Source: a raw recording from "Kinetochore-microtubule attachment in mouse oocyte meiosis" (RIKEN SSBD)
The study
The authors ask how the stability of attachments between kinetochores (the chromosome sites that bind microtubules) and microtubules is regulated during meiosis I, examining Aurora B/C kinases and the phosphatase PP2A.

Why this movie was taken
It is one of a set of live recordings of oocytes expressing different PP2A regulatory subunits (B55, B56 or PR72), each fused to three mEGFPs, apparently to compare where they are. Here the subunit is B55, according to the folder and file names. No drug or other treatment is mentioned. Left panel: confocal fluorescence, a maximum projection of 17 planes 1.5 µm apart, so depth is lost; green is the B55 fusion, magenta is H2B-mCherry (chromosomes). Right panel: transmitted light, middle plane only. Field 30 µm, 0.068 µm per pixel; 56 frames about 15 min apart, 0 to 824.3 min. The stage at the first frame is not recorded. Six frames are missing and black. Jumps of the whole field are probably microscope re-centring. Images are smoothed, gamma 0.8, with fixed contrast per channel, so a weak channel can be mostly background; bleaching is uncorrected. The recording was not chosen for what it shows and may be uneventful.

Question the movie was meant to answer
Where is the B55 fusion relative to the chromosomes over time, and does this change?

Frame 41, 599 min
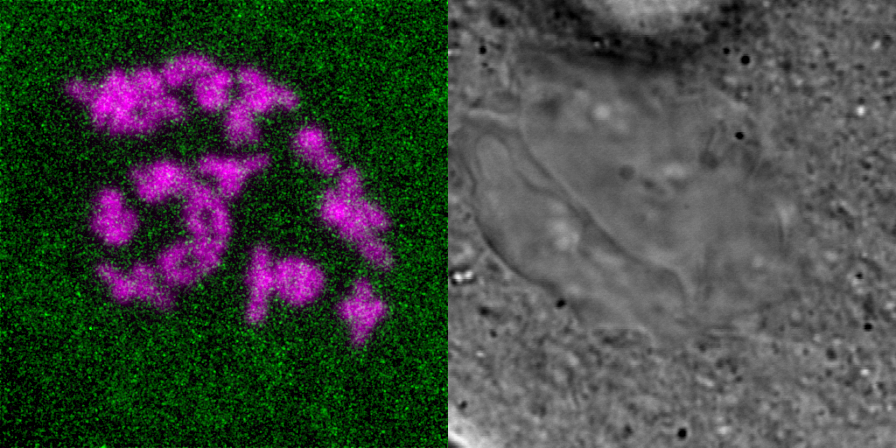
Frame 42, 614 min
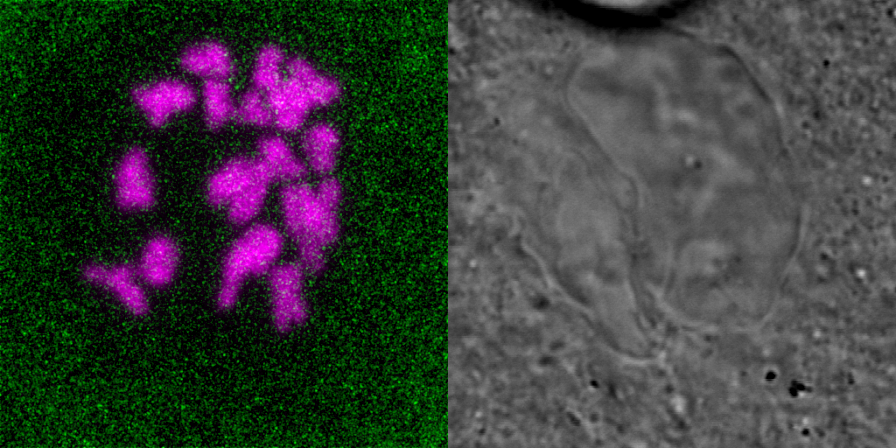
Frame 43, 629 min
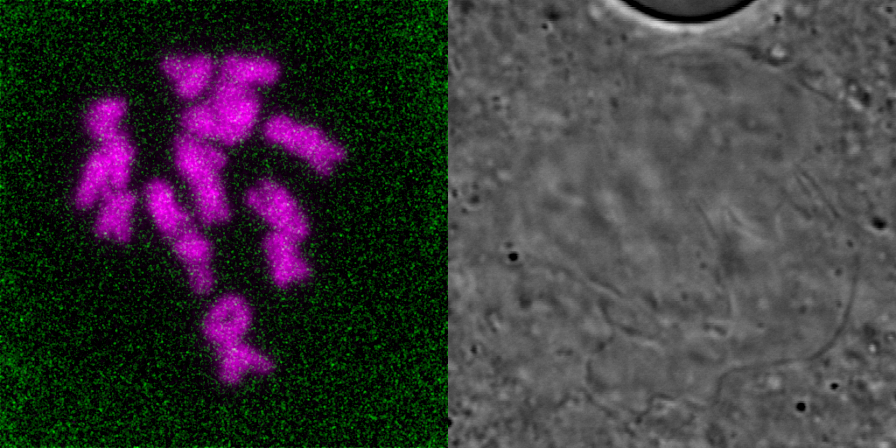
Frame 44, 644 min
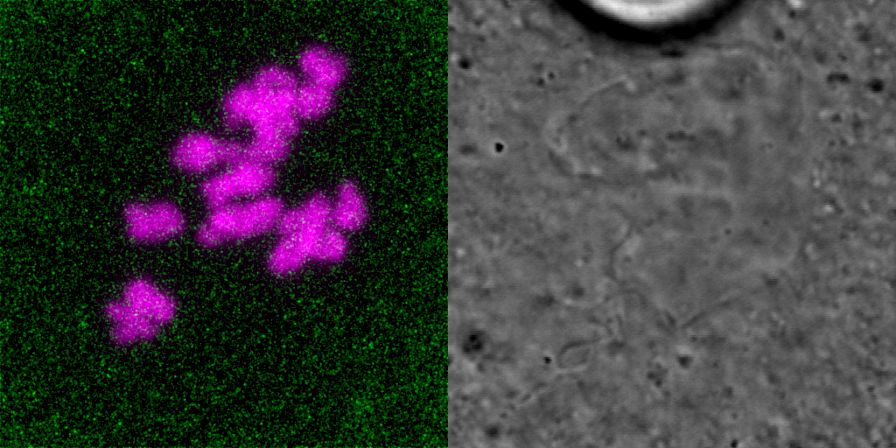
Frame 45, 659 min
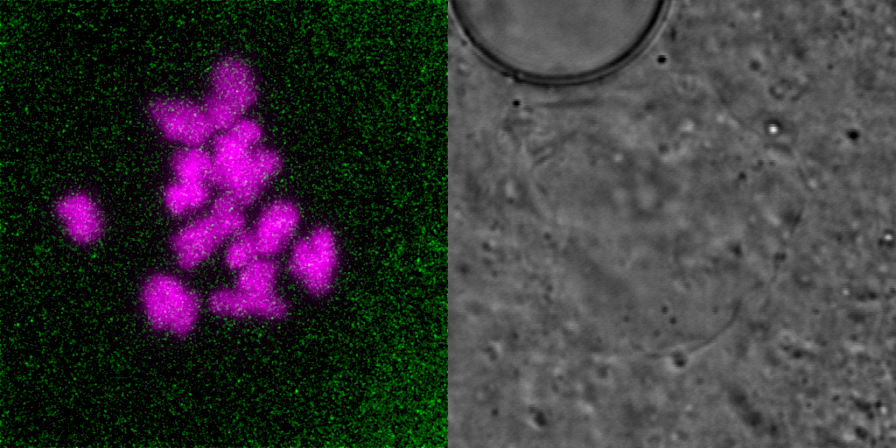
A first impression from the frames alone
B55 enters at barrier failure, then becomes sparse again around the chromosomes. Frames: B55 between the chromosomes matches its cytoplasmic level at 585 and 599 min. From 614 min it is lower there, and it stays low to 824 min, after the last membrane strands are out of view. A simple breach predicts lasting equalisation. Inference: a forming spindle, condensed nuclear material or membrane sheets exclude the large fusion, or organelle-rich cytoplasm retains it. A region where this phosphatase is scarce could favour Cdk1 phosphorylation near chromosomes. The boundary is gradual, and a shift in sampled depth or uneven illumination could add to it.

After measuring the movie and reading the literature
Dim zone around egg chromosomes, in some eggs
After the egg's nucleus opens, green B55 signal is lower around the chromosomes than farther out in 2 of 4 eggs, absent or reversed in the other 2, and also seen in the one egg carrying a different subunit (PR72), so it is not a fixed or B55-specific feature and its cause is untested.

When the nucleus of an oocyte opens, a cytoplasmic protein should flood in and stay mixed. What is seen in L10 agrees with the first reader: green near the chromosomes is equal to or above the distant level at frames 40-41 and then 0.35-0.50 of it in all seven later frames tested. What causes this is untested. The needed controls (free 3mEGFP, an uninjected oocyte, an organelle marker, single planes) are not in the dataset.

Other oocytes narrow the claim. With the same B55 fusion, 2 of 4 show a zone: L10 within two frames of nuclear opening and L15 only after about three hours, then losing it. L13 shows none and L19 is brighter inside. The one PR72 oocyte also develops a late zone; the one B56 oocyte does not, though kinetochore signal confounds it. So the zone is neither constant for B55 nor specific to it.

The data format could have produced part of it. The left panel is a maximum projection of a 24 µm stack whose depth may shift. At frames 39-43 mean green jumps from 23 to 43 and back, the droplet changes position and focus, and the inside at frame 40 exceeds the sampled cytoplasm of frame 39, which mixing alone cannot do. The equality at frames 40-41 is therefore not clean evidence of entry. Later the inside lies near the display floor, so depletion cannot be quantified. Against depth as the whole cause, H2B stays steady.

My preferred inference, at about 0.4, is that the excluded green belongs to granular, organelle-rich cytoplasm, as autofluorescence or bound fusion. Green follows granularity in the 3 oocytes with a zone and not in the 2 without, but that partly restates where the spindle is. Against it: L13 and L19 fade as far without a zone; in L10 the gap rises with green level; clustering outside is very weak and in most PR72 frames no clearer than inside; and a constant component does not fit L15. Exclusion by the spindle or membranes is not ruled out but must explain L13 and L19.

The nearest paper opened reports endogenous B55alpha throughout the mouse oocyte after nuclear breakdown, without a gap. Organelles surrounding the mouse spindle are known, and in worms soluble GFP concentrates in the organelle-free volume, the opposite of L10. What is left as new is the variation between four oocytes. The source paper and Figure S3B were not available. The proposed effect on Cdk1 phosphorylation is untested.

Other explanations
Depth/projection change as the main cause (0.25): fits the f39-43 jump and L15's loss of the zone near the cortex; against, zone stable from f43 with steady H2B. Whether stack depth differs between oocytes cannot be checked.
Exclusion of the fusion by spindle, nuclear material or membranes (0.15): fits 2 of 4 B55 oocytes and PR72; against, L13 equal and L19 higher inside, and L15 and PR72 level for about 3-4 h.
Specific retention of B55 on organelles (0.12): fits granularity; against, PR72 does the same and L19 is reversed.
Illumination or droplet shadow (0.03): zone persists without the top rows, though the droplet darkens the top.
Other or mixed (0.05).

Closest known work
PMC5432312 (opened, passages), nearest: mouse oocyte B55alpha immunofluorescence, nuclear at GV, then throughout the cytoplasm after GVBD with no specific accumulation. Same cell type and subunit family; differs in being fixed endogenous protein, nuclear at GV, no perichromosomal gap reported.
PMC6959240 (opened, passages): ER-like vesicles and then mitochondria surround the mouse MI spindle; same geometry, no B55.
PMC11222656 (opened, passages): in C. elegans oocytes mitochondria, yolk and lipid are excluded from the nuclear/spindle area while soluble tetrameric GFP concentrates there; resembles L13/L19, opposite to L10.
PMC9465306 (opened, passages): review, B55 cytoplasmic throughout the cell cycle.
PMC9562116 (not opened, listing): FAD autofluorescence in oocyte complexes.
Left as new: only that a live B55 fusion signal varies between oocytes from a perichromosomal gap (2 of 4) to none (1) or spindle-area enrichment (1).

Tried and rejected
'Fading reveals the zone' as a general rule: fails in 2 of 4 B55 oocytes. Constant excluded component: fails in L15. A common clock from NEBD: onset about 1-2 (L10), 13 (L15) and 16 (PR72) frames, none in L13/L19. Two-channel attenuation: H2B steady. Droplet shadow as the whole cause: zone persists with rows 0-111 removed. My first version called the finding an artefact at 0.65; the added test does not support that confidence.

